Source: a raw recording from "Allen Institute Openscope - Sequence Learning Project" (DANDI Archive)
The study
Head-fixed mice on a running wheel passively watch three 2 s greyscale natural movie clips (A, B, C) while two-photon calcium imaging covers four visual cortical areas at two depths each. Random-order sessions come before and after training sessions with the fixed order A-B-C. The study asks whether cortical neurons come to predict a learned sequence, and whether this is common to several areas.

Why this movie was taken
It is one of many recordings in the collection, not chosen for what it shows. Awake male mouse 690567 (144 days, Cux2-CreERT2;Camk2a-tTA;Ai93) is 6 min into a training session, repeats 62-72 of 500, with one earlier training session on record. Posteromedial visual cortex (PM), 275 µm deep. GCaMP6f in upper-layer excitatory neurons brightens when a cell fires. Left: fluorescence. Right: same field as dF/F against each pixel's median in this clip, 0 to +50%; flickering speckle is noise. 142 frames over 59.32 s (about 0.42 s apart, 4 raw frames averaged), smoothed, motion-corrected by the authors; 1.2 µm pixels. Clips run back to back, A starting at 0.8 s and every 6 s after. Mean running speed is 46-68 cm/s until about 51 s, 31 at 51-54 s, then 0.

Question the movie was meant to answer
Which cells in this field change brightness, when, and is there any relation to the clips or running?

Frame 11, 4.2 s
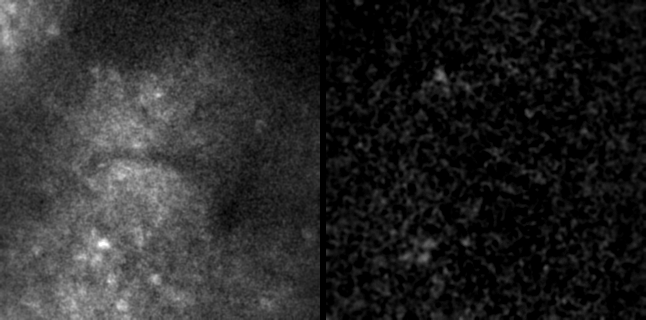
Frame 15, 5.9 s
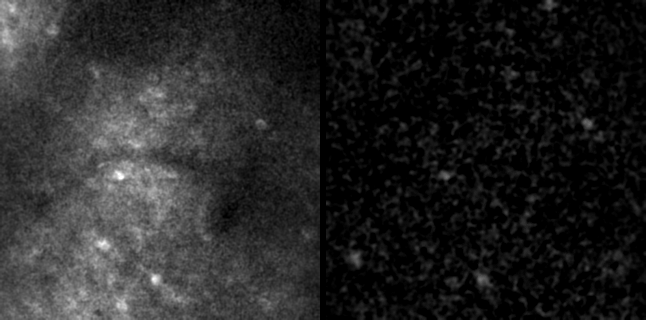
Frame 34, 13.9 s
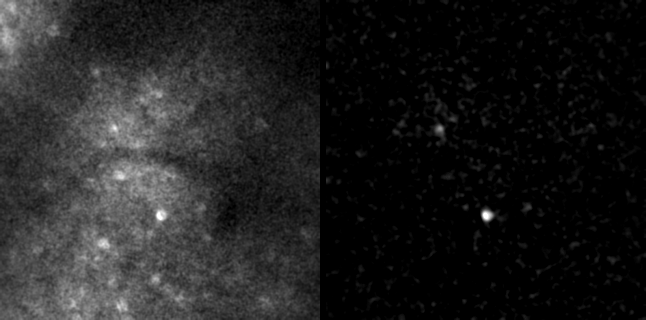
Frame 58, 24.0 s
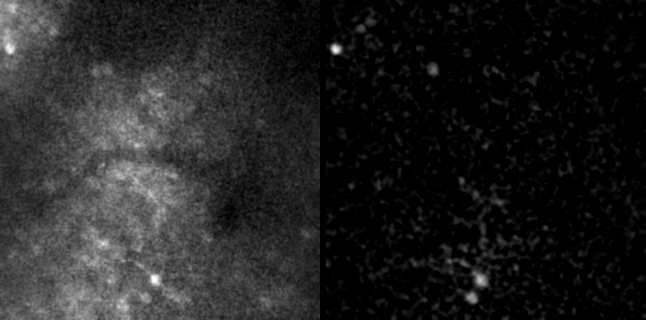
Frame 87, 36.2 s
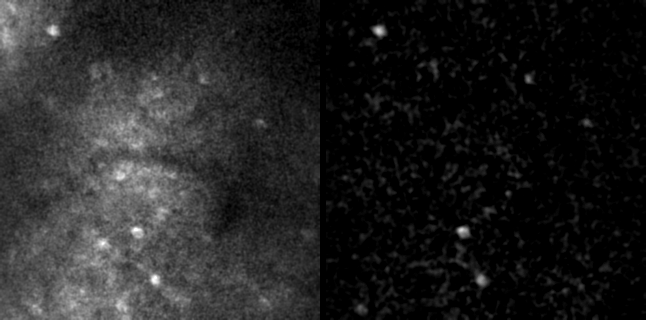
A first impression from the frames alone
A late-B source missed by the notes responds in nearly the same cycles as the isolated soma, about half a second after it. Seen: the kymograph has a second band just below the high-baseline soma, brightening at about 4.4, 16.4, 28.2, 34.4 and 40.3 s, always about 1.4-1.7 s into B. The 28.6 and 40.4 s frames show it as a separate spot. The isolated soma's ~1 s-into-B responses listed in the notes (3.8, 16.0, 27.8, 33.7, 40.0 and 51.7 s) fall in the same five cycles plus one. The late-B soma is listed in three of them (28.2, 34.5, 40.4 s). These cells therefore seem to succeed and fail together, in a fixed order. Inference: hits and misses may be shared across a small ensemble through gaze, arousal or common input, so 'unreliable' responses may not be independent noise. Ten cycles and a faint source make chance agreement possible.

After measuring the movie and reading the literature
Two cells often answer a clip together
In one minute of recording from mouse visual cortex, two cells about 57 µm apart agreed in 9 of 10 showings of a film clip on whether to answer the same moment of it, but this did not repeat in two other recordings of the same cells, and the third cell named by the first reader was not reliably in step.

The test that would decide this, the full 500 repeats with eye and pupil data, cannot be run here, and the sharing did not repeat: in two other movies of the same cells, late and faint shared no hit in 18 showings of clip B. Both movies hold few hits, so this is weak evidence, but it is not support.

What is seen in the main movie is narrower than claimed. The faint source is real, a soma-sized spot some 20 µm below the bright soma. It exceeds 10% in 5 of 10 B cycles and at no other time, always 1.4-1.7 s into the clip. It is not blur, motion or neuropil.

The late-B soma, about 57 µm away, agrees with it in 9 of 10 cycles at 3 SD (p 0.024) and 8 of 10 at 4 SD (p 0.083). Their amplitudes correlate at 0.92, and 0 of 1340 other sites match. Yet the best of 66 B-tuned pairs reaches this level in 9-33% of shuffles, and outside late B the two do not co-vary (r 0.06).

The isolated soma does not belong firmly with them. It responds in 6 to 8 of 10 cycles depending on threshold, also fires in other clips, and its agreement with either cell is not significant. It leads in 5 of 5 cycles by 0.6-0.8 s, but cells tuned to different moments of a clip always keep that order.

The cause is untested. Running looked plausible, since hits came at faster speeds than misses (p 0.03), but faint amplitude shows no rank relation to speed (p 0.40; 0.02 within the fast cycles), and the faint site answered B at rest in the random session. Cells tuned to the same part of B co-vary weakly (mean r 0.13, p 0.02) and others do not, which would suit gaze or common input. Optical bleed from another imaged depth is also unchecked. The faint site preferred B in random order before training (spatial control passed), so sequence learning is not needed.

Averaging four frames limits timing to 0.42 s but cannot couple separate cells. Taking ten of 500 repeats could.

The nearest known result is PMC13012721: similarly tuned neurons in mouse visual areas, PM included, share trial-to-trial variability. Nothing general is new here. Ordinary shared variability between one pair, or luck, is the best reading; the three-cell ensemble is unlikely.

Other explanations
(1) Chance in ten cycles. Late-faint 30%: 9 of 10 agreement has p 0.024, or 0.083 at 4 SD, and the best of 66 pairs reaches this r in 9-33% of shuffles. Isolated soma with the others: 65%.
(2) Running or arousal gates the cells. For: most slow cycles are misses; the nearly still day had few responses. Against: no speed relation within the fast cycles, faint hits at rest in the random session, late-faint r 0.90 after speed regression, no field-wide gain (mean tuned-pair r 0.007, p 0.32). As main cause 10%. Pupil not available; speed only as 3 s means.
(3) Gaze bringing one clip feature into both receptive fields. For: same-phase pairs mean r 0.13 (p 0.02), other-phase pairs not above chance; co-variation confined to late B. Untested; 30%, a mechanism within the best explanation.
(4) Neuropil, screen light, motion. Against: compact spot, result unchanged for neuropil coefficient 0-1 and disc radius 2.5-6 px, 0 of 1340 other sites match, motion at most 0.1 px. Local neuropil does co-vary with both cells (r 0.74, 0.81). 4%.
(5) Optical bleed from another depth imaged at the same time, making the faint spot a ghost of a cell in another plane. Untested: no other plane is provided. It would change where the source lies, not its timing. 8%.
(6) Late and faint are one cell. Against: 57 µm apart; each fires without the other (16.4 s; day 145 at 8.0 and 27.8 s). 2%.

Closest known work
Nearest: PMC13012721 (opened, passages), noise correlations in over a million pairs in mouse layer 2/3 V1, LM, AL, PM and LI, higher between similarly tuned cells, with naturalistic videos drawing on the same networks. Same kind of effect, including PM. Left as new here: nothing general, only one pair in ten cycles that did not repeat.
PMC4725109 (opened, passages): cat V1, noise correlations fall with cortical and tuning distance, natural movies included; anaesthetised cat.
PMC8397750 (opened, passages): mouse V1 movie responses are brief, precisely timed episodes with unstable gain, some shared across neurons; V1, other method.
PMC9020820 (opened, passages): behavioural state modulates mouse dLGN movie responses; bears on the running rival.
PMC8376248 (opened, passages): layer 2/3 ensembles, some present in one session only; other stimulus and method.
PMC4040453 (opened, passages): mouse V1 noise correlation dissociated from tuning; a contrary view.

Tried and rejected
Blur from the high-baseline soma. Neuropil, brightness, motion, disc size. One cell seen twice. Three-cell ensemble: the isolated soma's agreement is not significant at any of three thresholds. Field-wide gain. Running as main cause: my first report leaned on the hit-miss contrast (p 0.03); the rank correlation (p 0.40) and the fast cycles (rho 0.02) do not support it. Training as the cause. A check's ten-cycle summary had missing values from two windows past the end of the clip; it was redone in a check. Processing: four raw frames are averaged, with spatial smoothing of a pixel or two; this blurs timing below 0.42 s but cannot couple discs 47 px apart. The 59 s excerpt (10 of 500 repeats) could produce the agreement by luck. A literature search on crosstalk between planes gave nothing used here.

